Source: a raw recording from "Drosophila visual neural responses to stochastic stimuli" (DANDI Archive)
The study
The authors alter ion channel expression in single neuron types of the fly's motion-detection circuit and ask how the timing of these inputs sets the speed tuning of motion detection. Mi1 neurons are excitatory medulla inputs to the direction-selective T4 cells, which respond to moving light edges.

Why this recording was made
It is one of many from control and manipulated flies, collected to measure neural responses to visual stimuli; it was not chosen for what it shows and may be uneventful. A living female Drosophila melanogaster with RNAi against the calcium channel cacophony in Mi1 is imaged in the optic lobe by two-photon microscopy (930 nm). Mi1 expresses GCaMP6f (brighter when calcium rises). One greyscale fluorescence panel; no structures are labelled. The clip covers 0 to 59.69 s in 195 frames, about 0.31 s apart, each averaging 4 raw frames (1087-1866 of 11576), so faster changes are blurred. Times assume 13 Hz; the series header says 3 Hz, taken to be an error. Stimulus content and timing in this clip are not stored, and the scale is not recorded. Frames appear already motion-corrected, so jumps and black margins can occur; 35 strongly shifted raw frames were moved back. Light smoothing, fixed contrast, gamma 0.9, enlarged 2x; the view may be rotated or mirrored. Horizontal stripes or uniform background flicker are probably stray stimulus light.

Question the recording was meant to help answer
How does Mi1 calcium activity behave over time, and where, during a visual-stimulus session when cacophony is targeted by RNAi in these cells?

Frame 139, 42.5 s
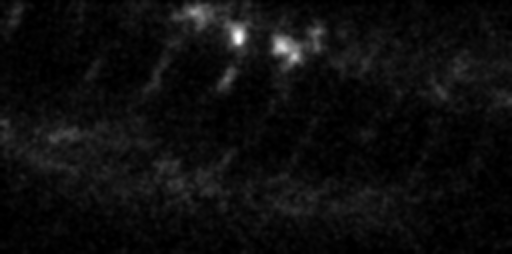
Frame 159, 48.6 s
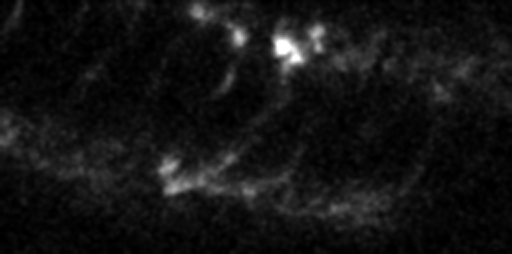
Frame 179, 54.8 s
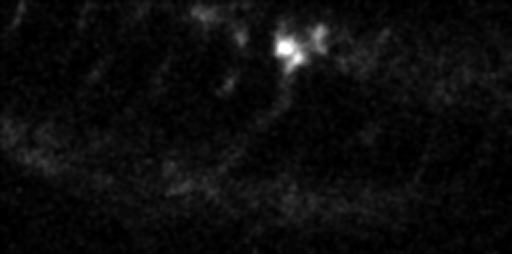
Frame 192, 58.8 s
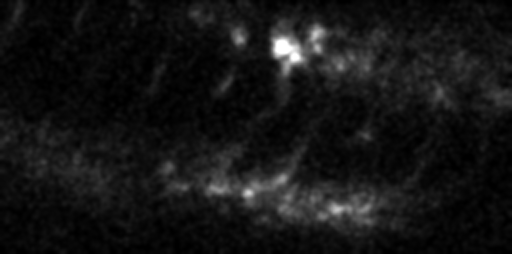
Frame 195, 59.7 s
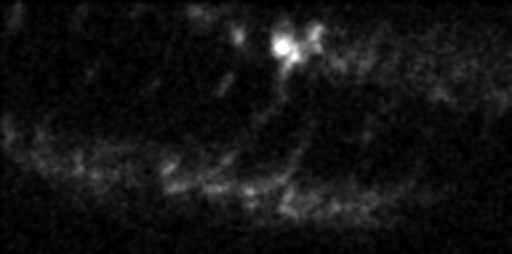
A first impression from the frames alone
One Mi1 cluster moves from brief events to a plateau lasting about 16 s. Seen: the cluster surges for about one frame at 7.4 s, more than doubles at 22.2-22.8 s, nearly doubles again at 37.8-38.8 s, dips at 42.5 s, then stays near display saturation from about 43 s to the end. Its outline is stable, and neighbours rise and fall independently. Established: GCaMP6f decays over a few hundred milliseconds, so a plateau this long needs sustained calcium or an optical cause. Inference: tonic or repeated visual drive, slow extrusion, a depolarized or damaged cell, altered handling after cacophony loss, or slow drift into focus. According to the summary, control arbors can stay raised this long but do not show a comparable net gain.

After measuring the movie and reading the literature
One fly neuron's branches stay lit 17 seconds
In one of three flies with a calcium channel knocked down, a single patch of visual-neuron branches went from sub-second flashes to staying almost four times brighter for the last 17 seconds of the clip, while its neighbours did not; why is not known.

Mi1 neurons in the fly medulla carry light-increment signals to the motion detectors. In this RNAi fly one patch of Mi1 arbor departs from its neighbours. What decides its meaning is missing: there is no structural channel, no stimulus log and nothing after the clip ends.

What is seen. Early on the patch flashes with its neighbours, with single-frame peaks at 7.4 and 15.4 s of about 3.5 times its starting level. At 22 s its floor roughly doubles, at 38 s it surges, at 42.5 s it dips, and from frame 140 it stays high for 17.2 s to the clip end, almost four times its start. The arbor beside it and the neurite leaving it rise too. The first reader's observation holds, though the change is staged. Display clipping flattens the bright core, but the less bright arbor shows the same plateau. Averaging four raw frames blurs fast flicker, so repeated brief events could pass for a steady level; the excerpt hides whether it recovers; and motion correction leaves shifts of a few pixels.

Calcium or optics? Some evidence goes against calcium. Depth drifts slowly: structural similarity falls from 0.99 to 0.80. The 38 s surge falls on a shift of up to 2 px. Early events coincide with movement. The balance of the two cluster spots changes and the neurite gains more than expected. Yet masked structure changes no more across any step (0.94-0.95) than between other windows (0.92-0.95), the plateau persists in frames with no residual shift, and the cluster's gain of about 2 log2 units exceeds the rest of the field (maximum 1.48). A real rise is the better reading, at about 0.75.

Cause is untested. Mi1 is known to hold a sustained plateau in light (PMC13211874), so tonic drive to one column is the simplest candidate; injury remains open. Slow calcium removal after cacophony loss is disfavoured, because early events ended within two frames and neighbours with the same RNAi, and 2 of 2 other RNAi flies, lack it.

Frequency. Two of 25 bright spots here, both in this region, and 0 of 125 in five other movies match it. The longest run elsewhere is 15.1 s in a control, against 22.5 s; the largest net gain is 1.95 against 4.7. One cluster in one fly cannot be tied to genotype.

The deep layer at the end of the traced path did not follow, but the terminal was not identified and the check in a second column also failed, so a split within one cell is only a lead. The source paper could not be opened.

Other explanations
1. Depth drift or movement as main cause: about 0.18. For: the shift at the 38 s surge, the slow structural change, changed spot balance, neurite gain. Against: no excess structural change at any step, dip at 42.5 s while shift stays -1 to 0, gain beyond the rest of the field. Would need a red channel or depth stack to settle. 
2. Tonic or repeated visual drive to that column: about 0.35. For: Mi1 holds a sustained plateau in light (PMC13211874). Against: no other column is held up, so the stimulus would have to favour one or two columns. Untested: no stimulus log. 
3. Depolarised, injured or overloaded cell: about 0.22. For: local, staged, no recovery in the clip, larger half-maximum area (partly clipping). Against: partial recoveries until 42.5 s. Untested: later frames. 
4. Slow calcium removal after cacophony loss: about 0.07. Against: early events ended in 1-2 frames; neighbours and 2 of 2 other RNAi flies lack it. 
5. Display saturation creating a false plateau: rejected, since the adjacent arbor plateaus below saturation. 
6. Stray background light: no support, background flat. 
7. Other (neuromodulation, network state): the remainder.

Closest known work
Nearest: PMC13211874 (opened, passages only): Mi1 GCaMP6f answers full-field light with a transient that decreases to a sustained plateau. Same: cell type, indicator, sustained elevation. Differs: known light timing and averaged responses. Left as new: only that here one arbor rises in stages and stays up while its neighbours do not, in one clip. 
PMC7485980 (opened): serotonin raises L2 terminal calcium gradually via 5-HT2B; some Mi1-like cells express 5-HT7. Differs: L2, bath drug. 
PMC4374850 (opened): cac mutant photoreceptor terminals degenerate with autophagy defects. Differs: no live calcium; photoreceptors. 
PMC4208781 (opened): multiphoton damage raises endogenous fluorescence. Differs: label-free, other tissue and irradiance. 
PMC6079023 (opened): Mi1 calcium falls when L1 is activated, layers 8-10. Differs: opposite direction. 
PMC13643278 (opened): ion channel locations in the optic lobe; no such activity in the passages read. 
PMC6095605 (abstract only): gain-of-function cacophony makes synapses hyperexcitable; opposite manipulation.

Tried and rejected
Residual shift against brightness: detrended r -0.26 to +0.27, but the 38 s surge does coincide with a shift. Structural drift by epoch, sliding window and across steps: slow drift real, no jump at the steps. Neurite as a low-pass of the cluster, tau 0-12 s: best near 0.3 s; no clear slow filling, and every version underpredicts the plateau. Loss of flicker as a sign of indicator saturation: adjacent arbor 99 to 54, but neighbours 93 to 43 and 184 to 76, so not diagnostic. Whole-column plateau: not shown in the deep layer. A check stopped on a missing-value error before the control spots; redone in a check. A check (band-wise shifts) returned nothing; a reduced version ran as a check, so separate-band shifts were not obtained.

